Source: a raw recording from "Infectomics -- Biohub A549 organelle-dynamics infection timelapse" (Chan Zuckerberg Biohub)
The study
Live A549 human lung adenocarcinoma cells carrying fluorescent reporters are imaged in 3D over time on a combined label-free and light-sheet microscope (Mantis), with or without virus. With this marker the archive holds 30 Zika fields (MOI 5, five wells) and 6 uninfected fields (one well). Fields of one well can overlap and are not independent replicates.

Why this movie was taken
It is one recording of a collection that follows organelles during infection; nobody chose it for what it shows, and it may be uneventful. Cells received Zika virus at MOI 5. Left panel: fluorescence, green = TOMM20 (mitochondria), magenta = pAL17 (viral infection reporter). From general knowledge, not the record, such flavivirus sensors are anchored in the endoplasmic reticulum and move into the nucleus once the viral protease cuts them. Right panel: label-free phase of the same field, one plane. 61 frames, 30 min apart, 5 h to 35 h after infection (taking the archive's 'hours post perturbation' as the first frame); 0.227 µm per pixel. Fluorescence is a projection that may not span the cells' whole depth, shown with fixed contrast and gamma 0.7; the brightest parts can saturate. Bleaching, drift and focus are uncorrected.

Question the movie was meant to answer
Do the reporter's location and brightness, the mitochondria and the cells' shape change over this period, and if so when, how, and in which cells?

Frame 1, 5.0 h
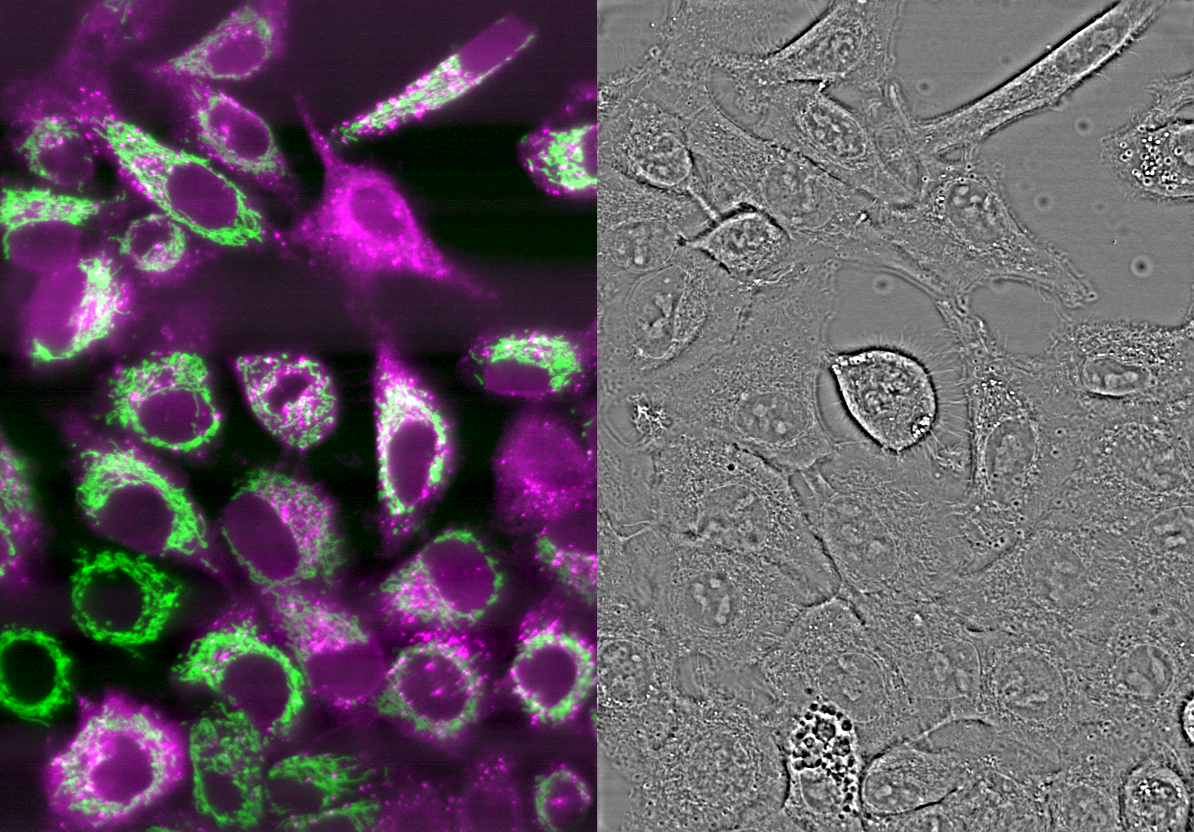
These A549 cells are an epithelial-derived lung cancer line, spread as a patchy sheet, and they are five hours into exposure to Zika virus. Zika enters by endocytosis, and its RNA is translated at the ER into a polyprotein that viral and host proteases cut apart; replication compartments then form from ER membrane. If pAL17 works like related sensors, which carry a nuclear localization signal and are held at the ER until the viral protease cuts them [PMC9640912], nuclear gain over each cell's own baseline would report infection. TOMM20, in the outer mitochondrial membrane, shows whether mitochondria fragment, cluster or collapse along the way.

For now most cells look healthy: their mitochondria form threadlike networks around or to one side of the nucleus, and phase shows flat cells with distinct nucleoli. pAL17 lies in cytoplasmic haze and puncta, and many nuclei already hold a moderate signal. Uninfected fields of the same series show just as much at this time, so this is the sensor's baseline, from leak or out-of-focus light, rather than early cleavage. Expression is uneven: one spread cell has strong pAL17 with almost no TOMM20, while two ringed by bright mitochondria have little pAL17, so those two could be infected without reporting it. One compact cell tethered by fine retraction fibres and one heavily vacuolated cell are already unusual, probably too early to blame on the virus.

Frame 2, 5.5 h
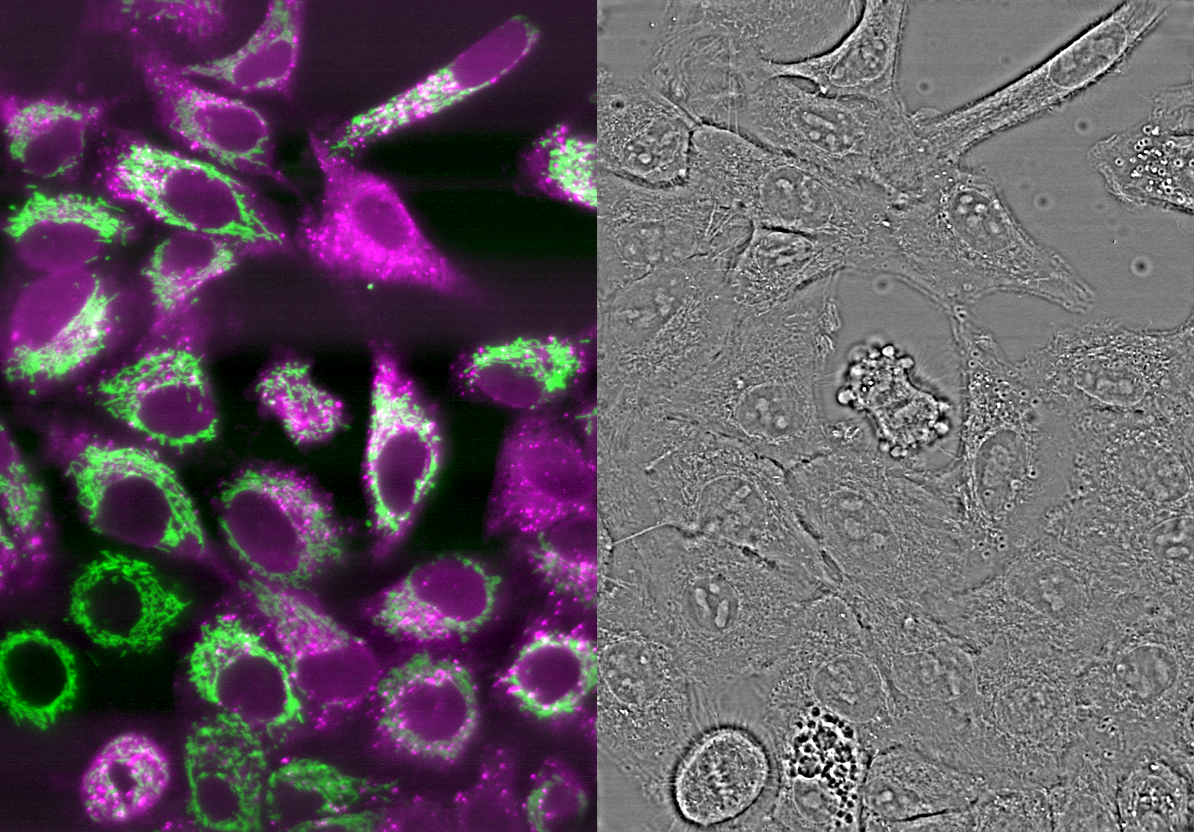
Cell division, rather than infection, accounts for the clearest changes in this half hour. Near the bottom, a spread, pAL17-rich cell has detached from its flat shape and rounded up. Phase shows a band across its middle, and mitochondria and pAL17 surround a dark central zone, as expected when chromosomes line up at metaphase. The compact cell I called unusual was probably mitotic too: its retraction fibres fit mitotic rounding. It is now elongated, slightly waisted and blebbing mainly toward its two ends, which suggests anaphase or early cytokinesis, when cortical tension relaxes at the poles. Apoptotic blebbing remains possible, though its mitochondria are still threadlike; two daughters would settle it.

A small, compact cell in the upper left has flattened and spread, perhaps after a recent division.

In the non-dividing cells, mitochondrial networks rearrange but stay filamentous, and nuclear pAL17 shows no convincing rise. Nuclear breakdown in mitosis can itself redistribute the reporter, so dividing cells need a fresh baseline.

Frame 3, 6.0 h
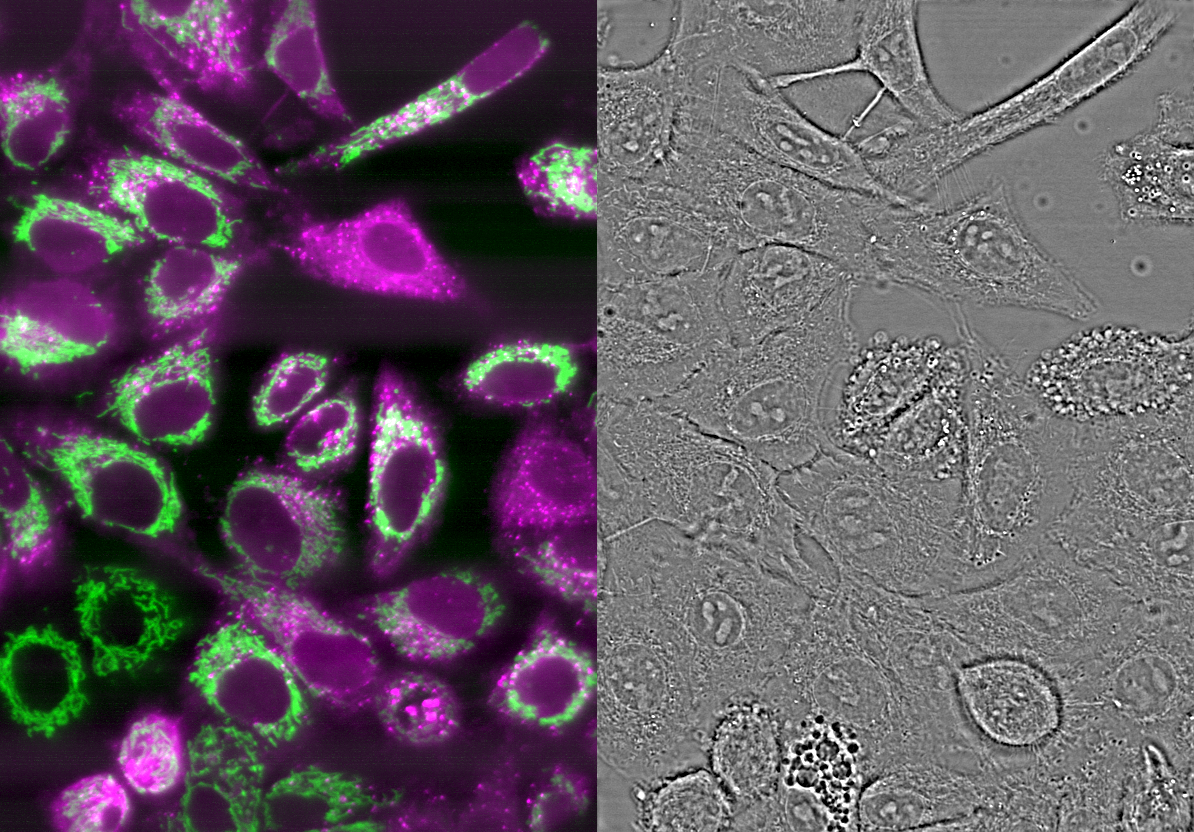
Both suspected mitoses have now produced daughters, so the sheet is still proliferating an hour into the recording. The compact, blebbing cell has become two adjoining cells, each with filamentous mitochondria around a clear nuclear zone; this settles it as division rather than apoptosis. The metaphase cell near the bottom has also split. Its daughters are still compact, so their bright pAL17 and TOMM20 probably reflect thickness and concentrated cytoplasm rather than new synthesis. Mitochondria went to both daughters in each pair.

A third, previously flat cell in the lower right has rounded up, with its mitochondria pulled in and pAL17 gathered into coarse clumps, probably early mitosis. At the right, another cell has retracted and developed a heavily blebbed margin while keeping a visible nucleus and bright perinuclear mitochondria; mitotic entry or stress could explain it.

The strongly pAL17-positive spread cell keeps a darker nucleus with a bright rim, consistent with ER and nuclear-envelope anchoring. Interphase cells show no clear nuclear gain or mitochondrial collapse.

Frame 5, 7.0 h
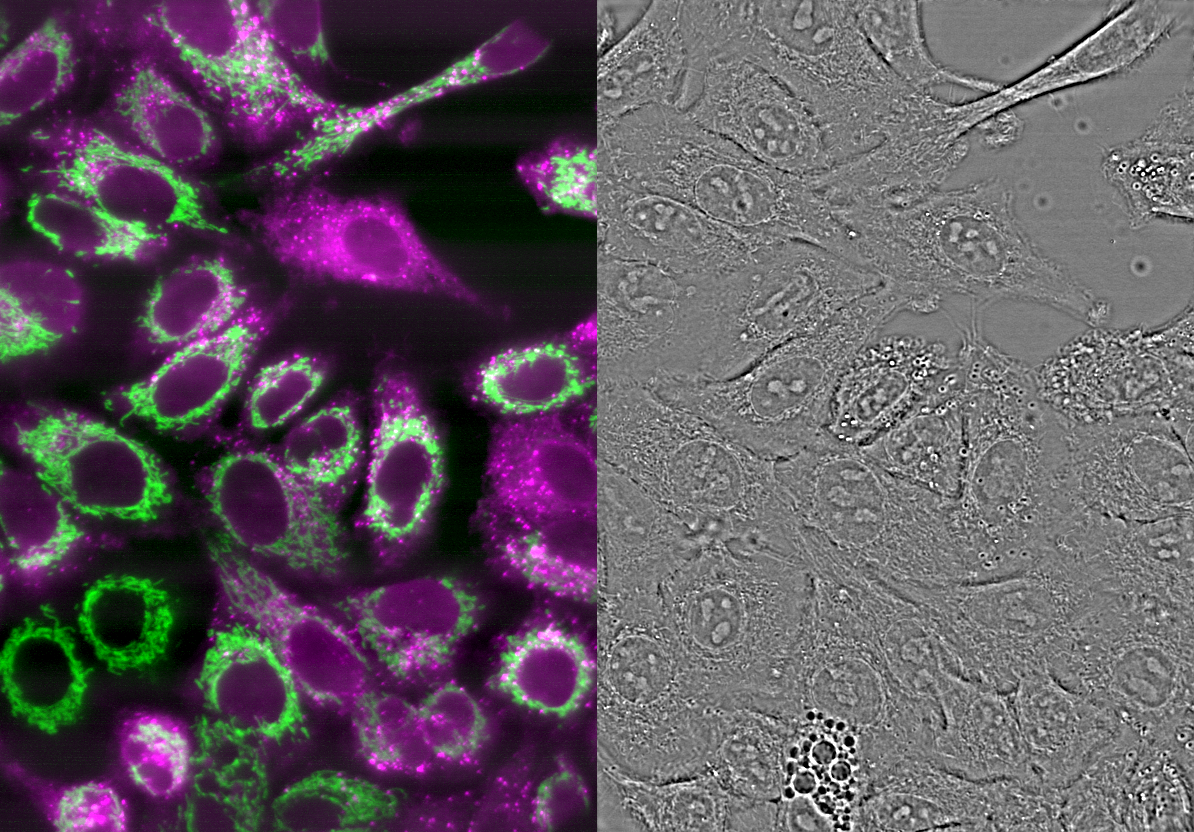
A third division has finished, and the new daughters are returning to interphase. The rounded cell at the lower right became two small spheres by 6.5 h, and both are flat by 7.0 h, with nuclei visible in phase. Their coarse pAL17 clumps have dispersed into puncta and haze, which points to mitotic reorganisation of the ER rather than viral damage. Recovery is uneven in the earlier central pair: one sister has spread, while the other stays compact and blebbed.

The blebbed cell at the right keeps its nucleus and its filamentous mitochondria, so mitotic entry now looks less likely; slow spreading or stress remains possible.

In the strongly pAL17-positive cell, the signal has gathered beside the nucleus, but the nucleus stays dimmer than its surroundings. This looks like ER or cell-shape rearrangement, not reporter release. One TOMM20-bright, pAL17-poor cell has drawn its network into a tighter perinuclear ring; its neighbour already had one, so this may be ordinary remodelling. No interphase nucleus convincingly gains reporter.

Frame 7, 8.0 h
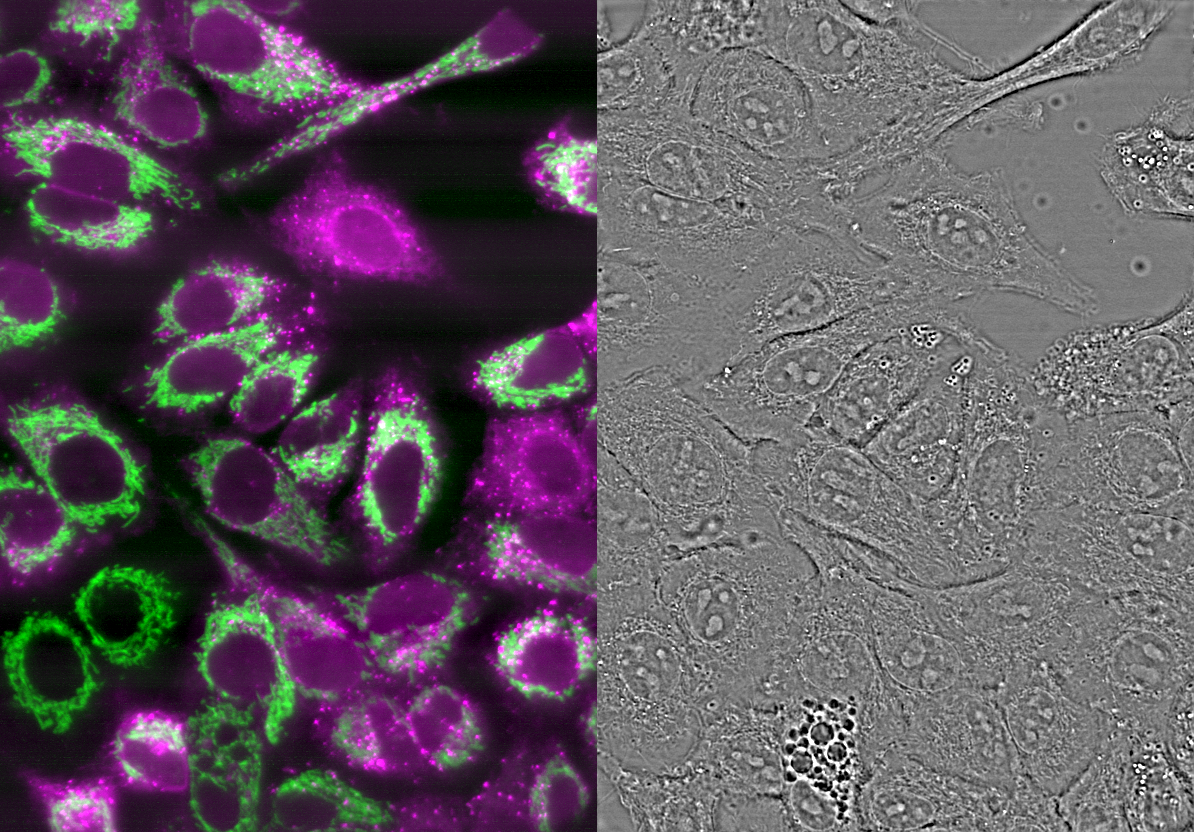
The central daughter pair has now completed its return to interphase. The sister that was compact and blebbed flattens, its margin smooths and nucleoli show clearly in phase, so its delay was slow re-adhesion rather than damage. Refractile vesicles remain clustered at the pair's outer edges, and both cells keep filamentous mitochondria.

The strongly pAL17-positive cell has pulled in its long tail, and the reporter beside its nucleus has spread out again, supporting reversible ER or shape rearrangement. Its nucleus now nearly matches the surrounding cytoplasm but keeps a brighter rim. Early reporter release is possible, but changing thickness or cytoplasm above and below the nucleus could do the same; it needs a sustained rise.

In the upper left, two neighbours have pressed together until their nuclei nearly touch. Their mitochondria crowd the outer sides, while a thin pAL17 line marks ER, probably nuclear envelope, squeezed between them. The two TOMM20-bright, pAL17-poor cells keep perinuclear rings and dark nuclei. Infection has no clear signature yet.

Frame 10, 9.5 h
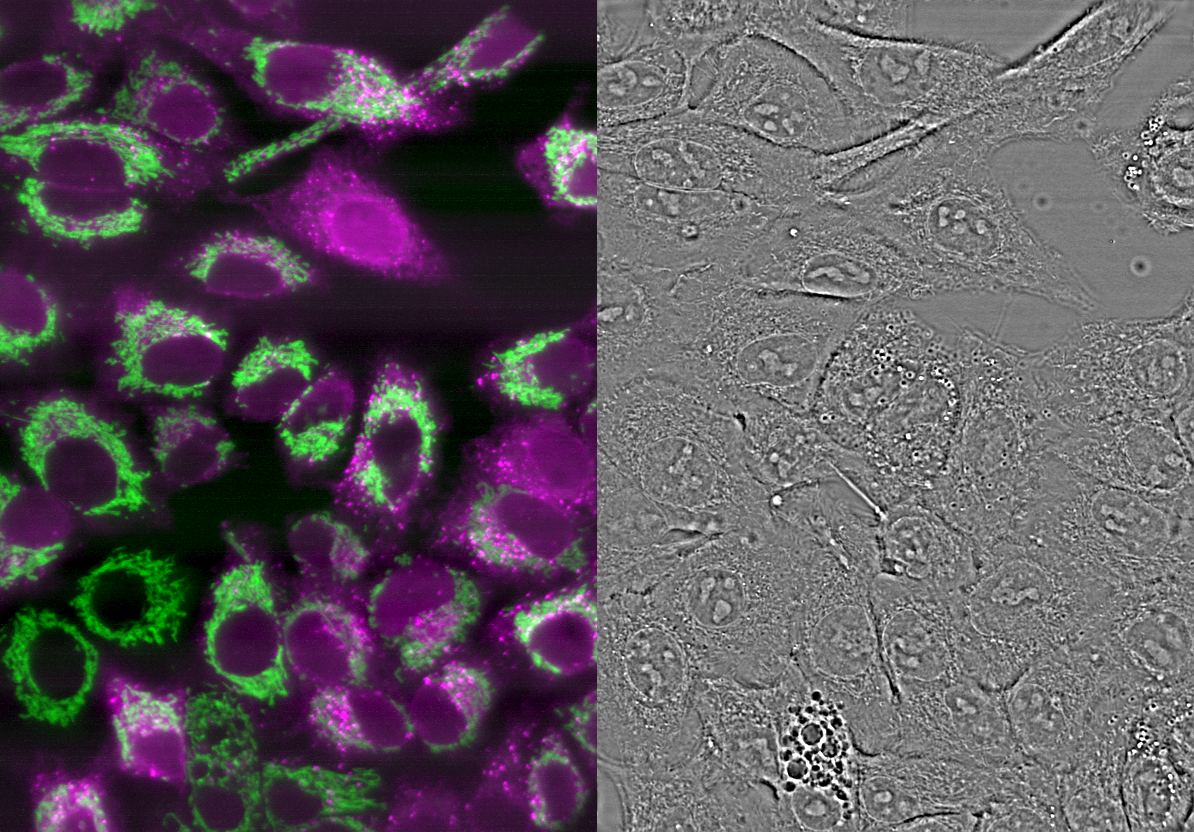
A fourth cell has gone through division, while the strongly pAL17-positive cell gives the first faint hint of reporter release. Its nucleus was slightly dimmer than the surrounding cytoplasm at 8.0 h and now just equals it, with the rim less distinct, although the cell keeps much the same spread shape. Protease cleavage would explain this, but the shift is small, the brightest areas may saturate, and thickness still matters; continued gain would strengthen the case.

The central dividing cell retracted by 8.5 h and lost its clear nuclear zone as mitochondria and coarse pAL17 clumps spread through it. By 9.0 h it was two daughters joined at a narrow neck, and by 9.5 h both are flattening around re-formed nuclei. A fine thread between them in phase is probably the stretched intercellular bridge, so abscission may be unfinished.

In the earlier central pair, refractile vesicles have moved from the outer edges to around the nuclei, perhaps by transport toward the cell centre. The TOMM20-bright, pAL17-poor cells keep filamentous rings and dark nuclei.

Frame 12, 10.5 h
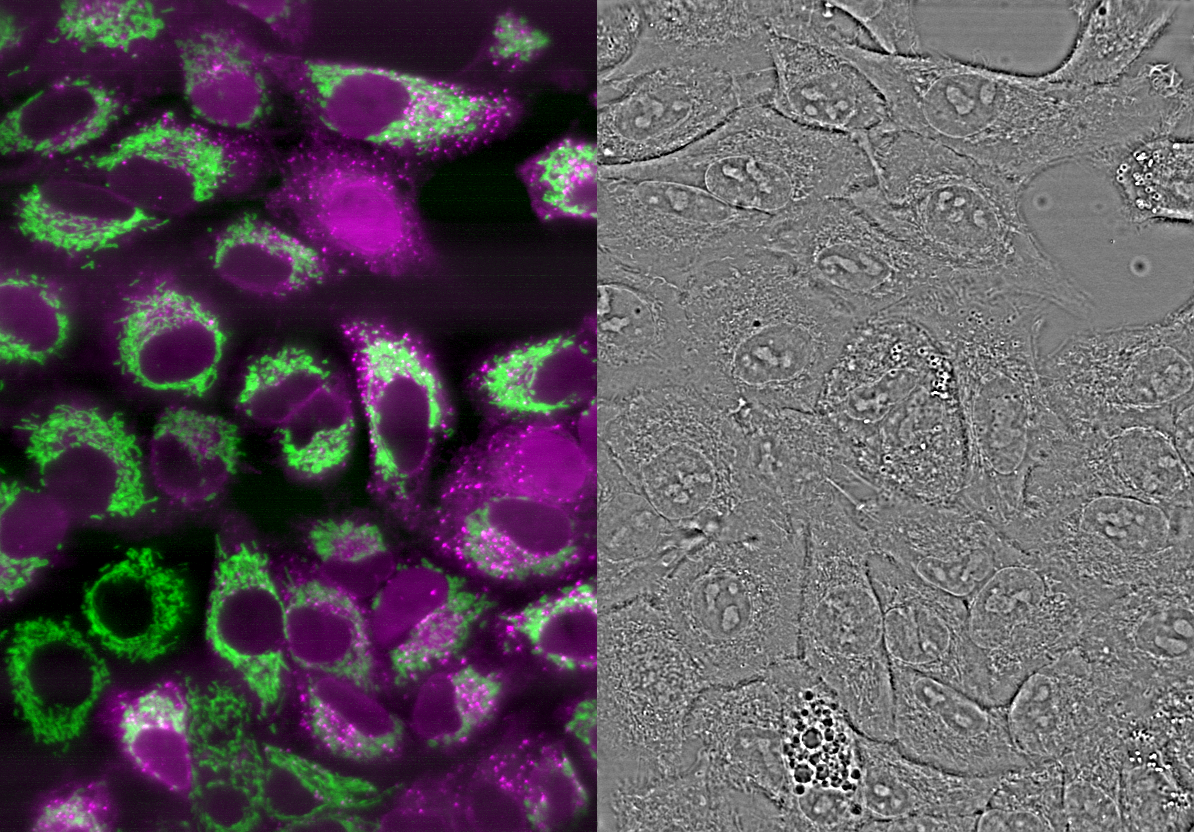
The strongly pAL17-positive cell continues, slowly, toward reporter release. Its nucleus does not fade after 9.5 h but brightens slightly, while the cytoplasm around it dims, so by 10.5 h the nucleus is about a fifth brighter than its surroundings, though its outline still blends into bright reporter on one side. With the cell's total pAL17 nearly constant, a shift from ER to nucleus explains this better than new synthesis; a change in thickness is not excluded. A second pAL17-rich, TOMM20-poor cell at the right edge has diffuse signal over its nuclear region without a clear gain; only a lasting rise would suggest infection.

Motility drives the clearest change: a long, mitochondria-filled process beneath the upper cell shortens by 10.0 h and is gone by 10.5 h. It probably belonged to the elongated cell at the upper right, which withdrew it as a trailing tail.

The newest daughters have flattened further and the thread between them has mostly gone, so abscission is probably near or complete. In the earlier central pair, refractile vesicles regroup at one edge, so their inward move was reversible, while a thin pAL17 line now marks where the nuclei press together. Mitochondria stay filamentous.

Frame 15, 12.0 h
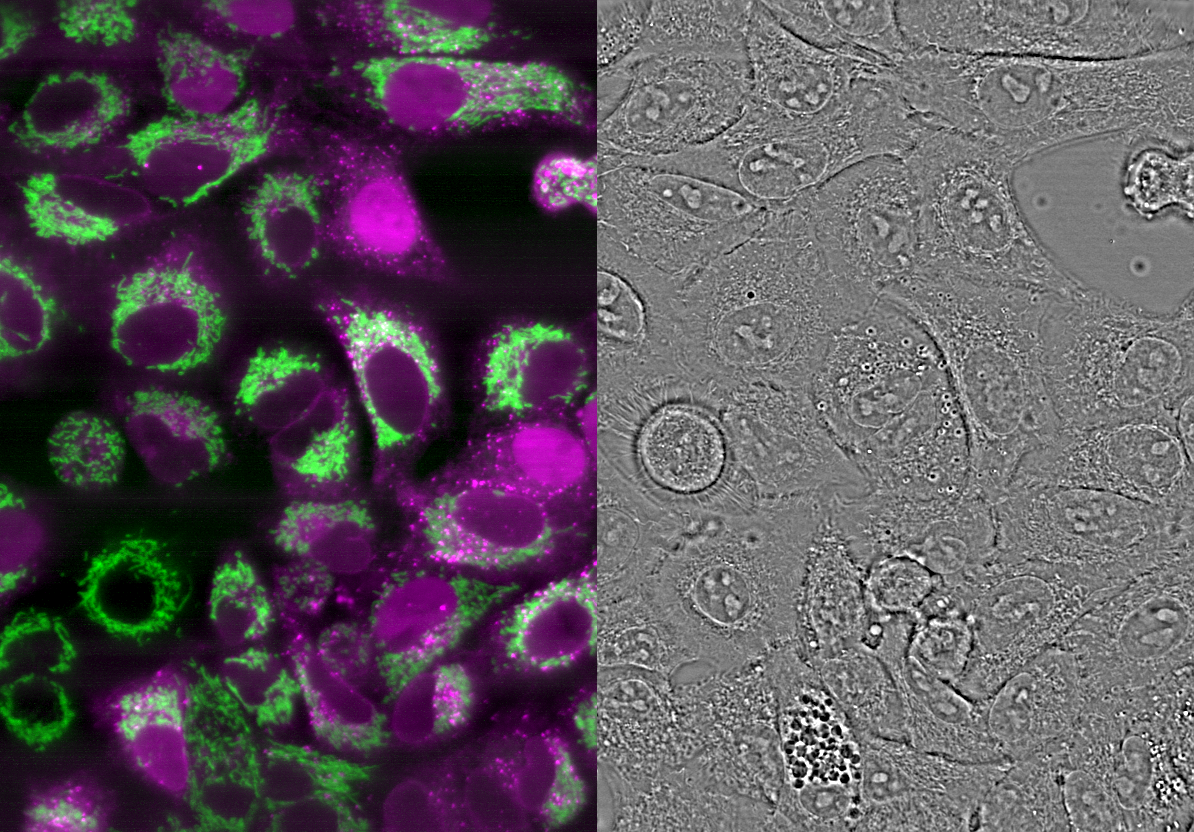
The strongly pAL17-positive cell now gives convincing evidence of reporter release. From 11.0 to 12.0 h its nucleus brightens into a sharply bounded oval, reaching about twice the signal of the surrounding cytoplasm, while the haze fades and the cell's total pAL17 hardly changes. That is expected if viral protease frees ER-anchored reporter for nuclear import; in U2OS cells with a similar sensor, dengue-driven import began about 8 h after infection [PMC9640912]. The second pAL17-rich, TOMM20-poor cell, at the right edge, shows a similar nuclear gain. Rounding or a thickness change would probably not separate nucleus from cytoplasm so clearly, though both cells have contracted somewhat, and persistence still matters.

Most neighbours show no such shift, and several divide. One TOMM20-bright, pAL17-poor cell rounds by 11.0 h and is two daughters by 11.5 h. In the lower centre, two adjacent cells divide half an hour apart; the later pair is still blebbing. A cell at the left has rounded with retraction fibres and mitochondria dispersed throughout, probably in mitosis. A vesicle-laden cell at the upper right edge retracts by 11.5 h and is now waisted, suggesting cytokinesis, though death remains possible. Interphase mitochondria stay filamentous.

